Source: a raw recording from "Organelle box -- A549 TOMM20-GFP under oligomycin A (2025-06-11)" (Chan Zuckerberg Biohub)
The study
Live, uninfected A549 human lung adenocarcinoma cells, endogenously GFP-tagged at TOMM20 (mitochondrial outer membrane), were given oligomycin A (0.5 or 5 µM), which blocks mitochondrial ATP synthase, or the vehicle DMSO, 3 h or 21 h before the first frame. Each of the six conditions has one well with nine fields; fields of one well may overlap and are not independent replicates.

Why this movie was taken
It is one field of well 01, the DMSO control for the later imaging window; these cells received no oligomycin. Top left: TOMM20-GFP. Top right: brightfield, one plane. Bottom left: nuclear stain. Bottom right: merge, GFP green and nuclear stain magenta. Spinning-disk confocal, 0.349 µm per pixel. There are only 3 frames, at 21, 22 and 23 h after treatment, so cells can move, divide or detach unseen between them. GFP is a maximum projection that may not span the cells' whole depth. Fluorescence is reduced in size and shown at fixed contrast with gamma 0.7; the brightest parts can saturate. Bleaching, drift and focus are uncorrected. The field was not chosen for what it shows and may be uneventful.

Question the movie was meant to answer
In vehicle-treated cells, what are the form, distribution and brightness of the mitochondrial marker, and do they, the nuclei or the cells change over these hours?

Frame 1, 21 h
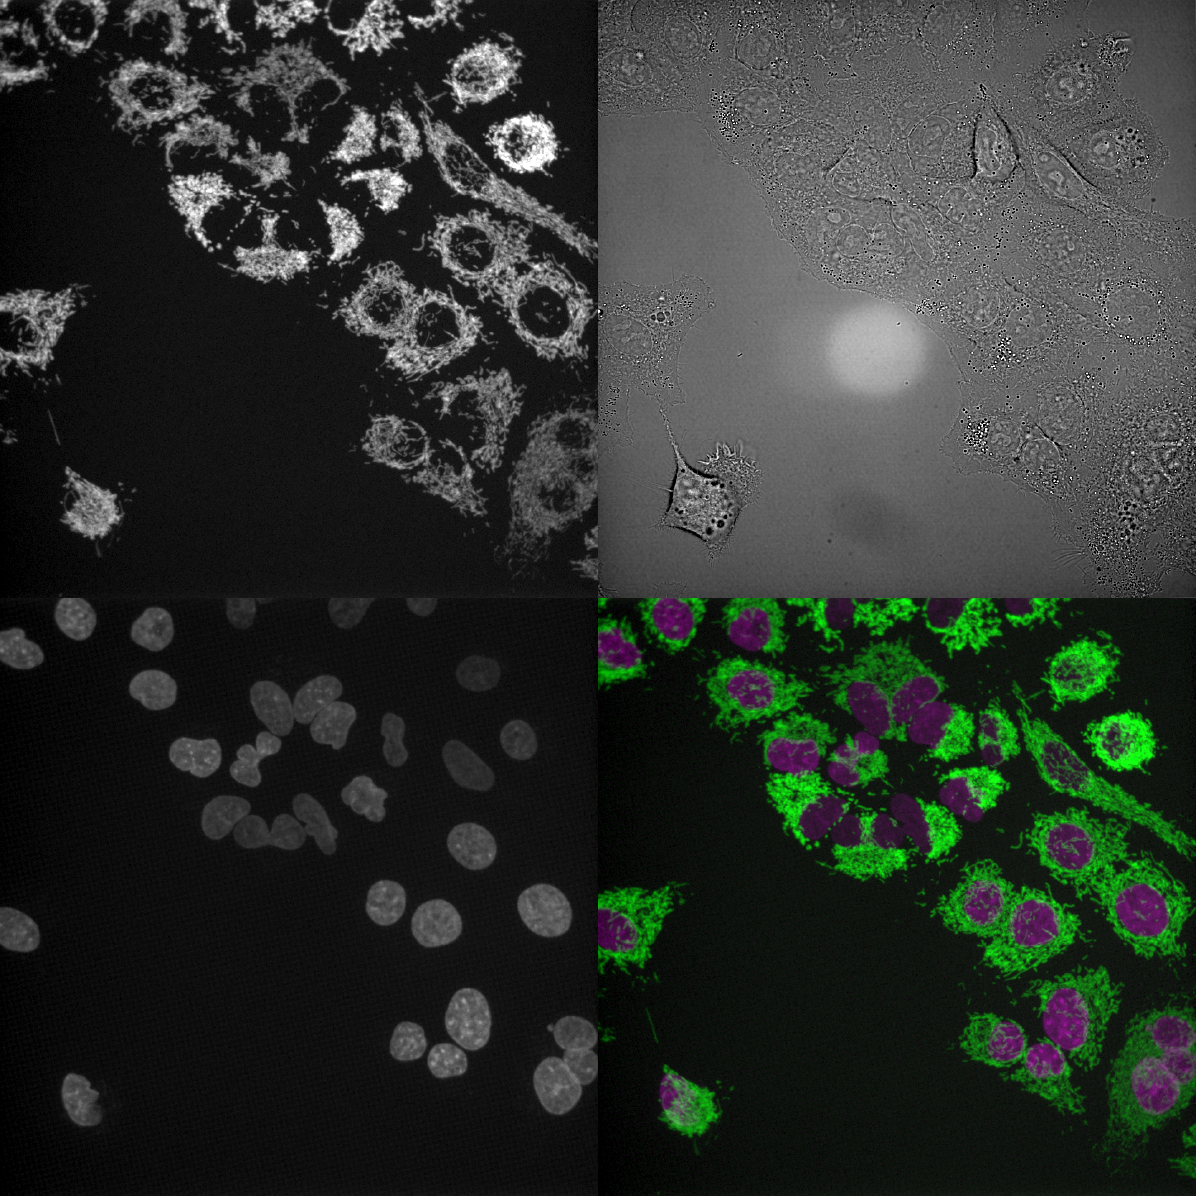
These A549 lung carcinoma cells carry GFP on TOMM20, an import receptor of the mitochondrial outer membrane, so the signal maps where mitochondria lie and what shape they take, not how well they work. In a respiring cell, the electron transport chain pumps protons across the inner membrane and ATP synthase uses their return to make ATP, while fusion, fission and transport along microtubules set the network's form. Oligomycin would block that synthase; these cells received only DMSO, so they provide the baseline.

At 21 h most cells hold dense, mainly thread-like mitochondria around the nucleus, thinning toward flat margins that brightfield shows extending further. The population is uneven: compact cells look brightest, probably because a projection stacks more mitochondria where a cell is thick, while a broad cell with several clustered nuclei is dimmer. In one group, a ring of nuclei, some lobed, faces a mitochondria-poor centre, with mitochondria mostly on the outer side. Brightfield shows contact lines between several of these nuclei, so cells polarised around a shared centre are likelier than one multinucleated cell, though not every border can be traced. An isolated cell holds large vacuoles or lipid droplets, spreads a ruffled margin on one side, and on another reaches the edge of a neighbour by a thin process about 20 µm long, with a thread of TOMM20 signal in it. No nucleus shows clear mitotic condensation. Untreated cultures evidently include considerable variety.

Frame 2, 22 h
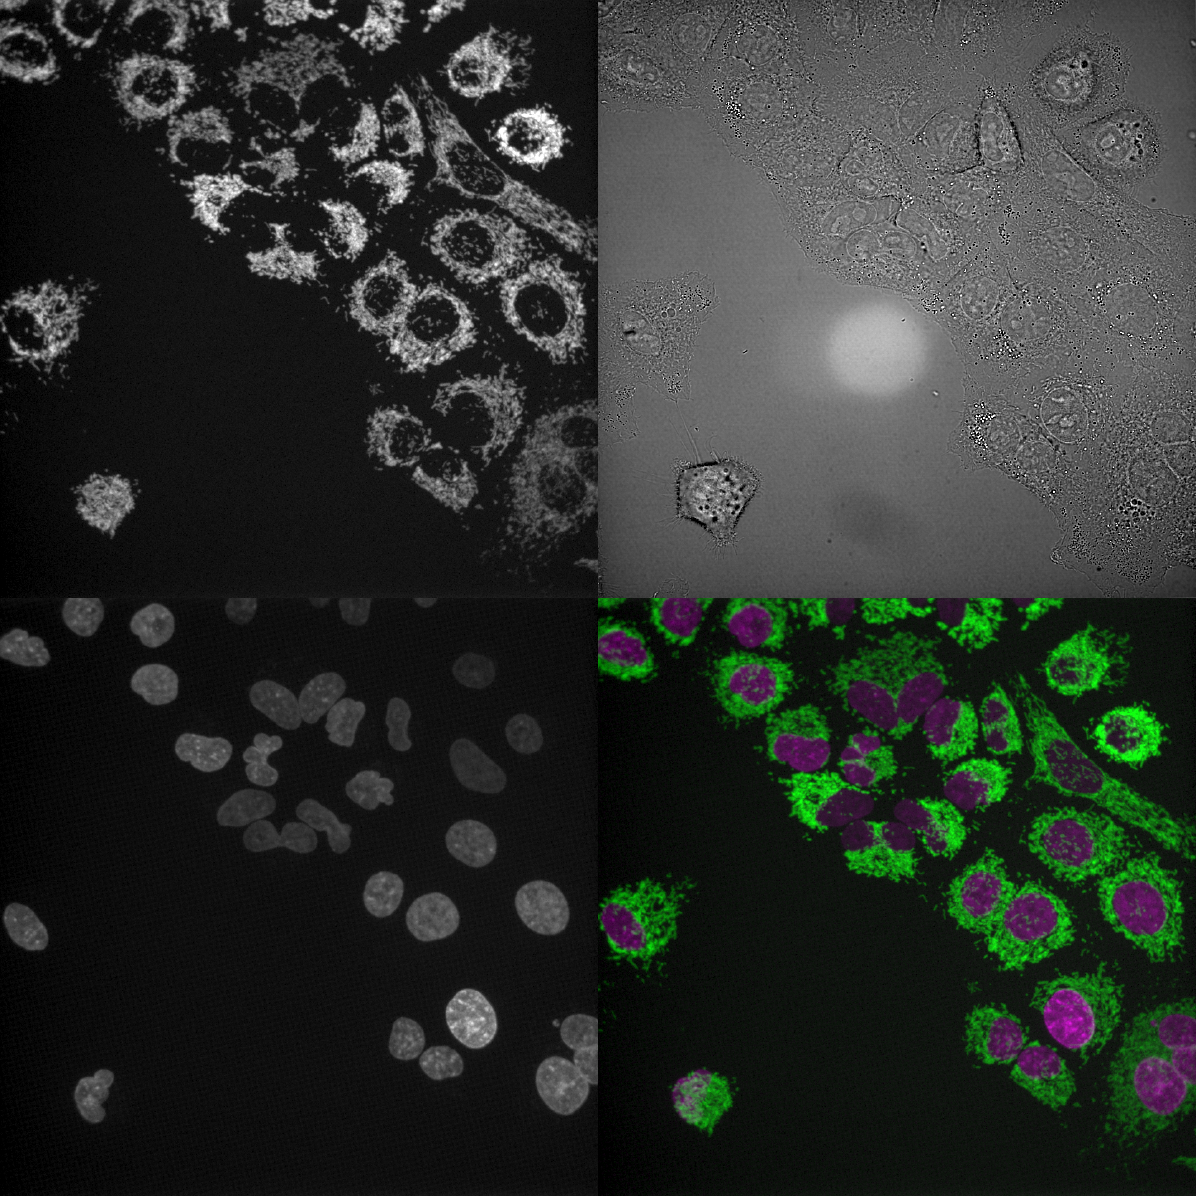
These control cells kept rearranging over the hour, but the population did not shift to a new state. The isolated vacuolated cell drew in its ruffled margin and is now a compact polygon. Its thick process has thinned to fine strands, one still reaching the neighbour's edge, and the TOMM20 thread inside it is gone. The cell probably pulled its cytoplasm back by actomyosin contraction while the strands stayed attached as retraction fibres, as in migrating cells generally; whether the mitochondrion returned with it or passed to the neighbour was not seen.

The nuclear ring persists, each mitochondrial cap staying beside its own nucleus or nuclear lobes while these shift and reorient. That stability and clearer brightfield borders further favour separate cells polarised around a common centre. Many networks look shorter and grainier than at 21 h, with fewer long threads at their edges. Fission could do this; a focus change may add blur, but single mitochondria lying over nuclei stay as sharp as before, so blur is unlikely to be the whole cause.

One large nucleus near the lower group stains about 1.6 times more strongly without changing size, while its two small neighbours faded slightly, and its overlying mitochondria have thinned. Early chromatin condensation is possible, but its outline is smooth and nucleoli still seem visible, so mitosis is not established.

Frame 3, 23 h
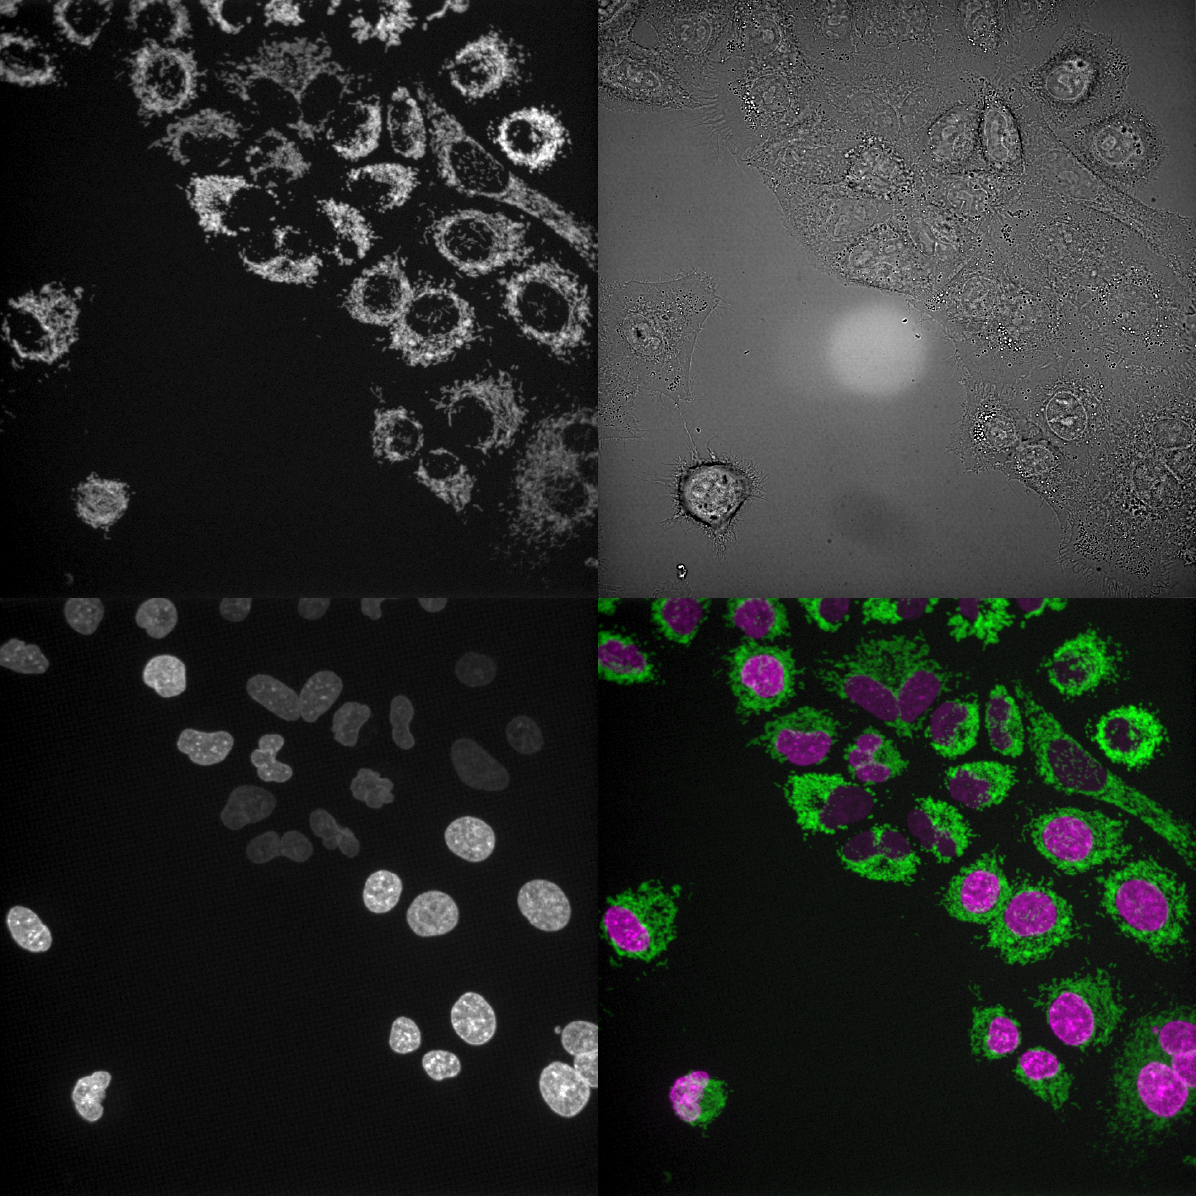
Several of these control cells contracted this hour and their nuclear stain diverged, although mitochondria mostly kept their layout. Margins drew back leaving fringes of probable retraction fibres, most plainly at the upper edge of the gap and around the lower group; one ring cell with a lobed nucleus gained a beaded, thickened rim. The vacuolated cell rounded further, with fine strands still reaching its neighbour.

Nuclei of the isolated cells, the lower groups and an upper cell facing the gap rose two- to threefold, whereas several in the ring and most beside the elongated cell stayed dim or faded. Interphase shapes persist, and this spread is too fast and widespread to be DNA replication. Uneven dye uptake or efflux is probable: a minority of A549 cells exclude Hoechst and are rich in the exporter ABCG2 (PMC6000669), though the dye here is not named. The large nucleus noted at 22 h stayed smooth as others caught up, so early mitotic condensation now looks unlikely.

That nucleus and its two small neighbours lost roughly a fifth to a quarter of their area, and the small cells' mitochondria drew in without clearly dimming. Contraction or stress with some chromatin compaction is possible, but compaction alone cannot double or triple the total stain of the small nuclei. Short threads remain common and mitochondria over nuclei are no shorter than at 22 h, but the long peripheral threads of 21 h have not returned and some cells show bright clumps.

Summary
Mitochondrial networks in A549 cells are shaped by fusion, fission and transport along microtubules. TOMM20-GFP marks their outer membrane, so it reports form and position but not ATP production. At 21 h, these DMSO-treated cells held mostly threadlike mitochondria around their nuclei, or capping one side of them. In the ring of nuclei, the caps mostly lay outward. By 22 h, many networks looked grainier and somewhat dimmer, while each cap stayed with its nucleus as the cells shifted. The isolated vacuolated cell drew in; its process thinned to strands that still reached its neighbour at 23 h, but the TOMM20 thread inside was gone by 22 h. By 23 h several other cells had also pulled back their margins, leaving fringes of probable retraction fibres. Nuclear stain had risen two- to threefold in isolated cells, the lower groups and an upper cell facing the gap but stayed low or fell in much of the ring and beside the elongated cell. Three lower nuclei lost about a fifth to a quarter of their area between 22 and 23 h. No frame shows a mitotic figure or clear cell death.

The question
The movie answers partly. All three frames show mainly perinuclear or one-sided networks, with short threads still common at 23 h, so the networks do not collapse, though the long peripheral threads of 21 h become scarcer. Marker brightness differs between cells, with compact cells brightest and a broad multinucleated one dim. Total TOMM20 signal falls by roughly a quarter from 21 to 23 h, partly through a smaller mitochondrial footprint; bleaching, focus and cell shape prevent reading this as TOMM20 loss. Graininess at 22 h could be fission with some defocus. Nuclei mostly keep interphase shapes, while their stain diverges strongly by 23 h. The other DMSO fields examined also dim, and cells contract and nuclei brighten unevenly in some of them, so these changes do not require oligomycin; stress from dye and repeated light is one possible cause. One field over two hours cannot establish a population baseline.

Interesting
1. Nuclear stain diverges between cells at 23 h as some of them contract. Cells probably differ in dye uptake or efflux, though altered chromatin access or stress is possible; Hoechst dyes and repeated ultraviolet exposure can themselves damage cells (PMC6123973), but the dye here is not named. The divergence is clear; its cause is uncertain. ABCG2 inhibition with Ko143, a DNA stain after fixation, and wells imaged only once at 23 h would separate transport, DNA content and imaging stress.

2. Ring cells keep most of their mitochondria outside a shared nuclear circle. Brightfield borders, visible in part at 21 h and clearer later, and unequal dye levels among ring nuclei favour separate, collectively polarised cells over a syncytium (moderate confidence). Membrane, centrosome and Golgi labels would test this, and a lamin label would define the lobed nuclei.

3. The vacuolated cell's process at 21 h reaches a neighbour and holds a TOMM20-positive thread, and fine strands still link the two at 23 h. It could be a tail thinning into retraction fibres or an intercellular bridge; A549 nanotubes can carry mitochondria when induced by HGF (PMC10427768). A tail is likelier given the contraction, but transfer is not excluded. Imaging every minute with membrane and actin labels, plus differently coloured mitochondria in mixed cells, would reveal retraction or transfer.

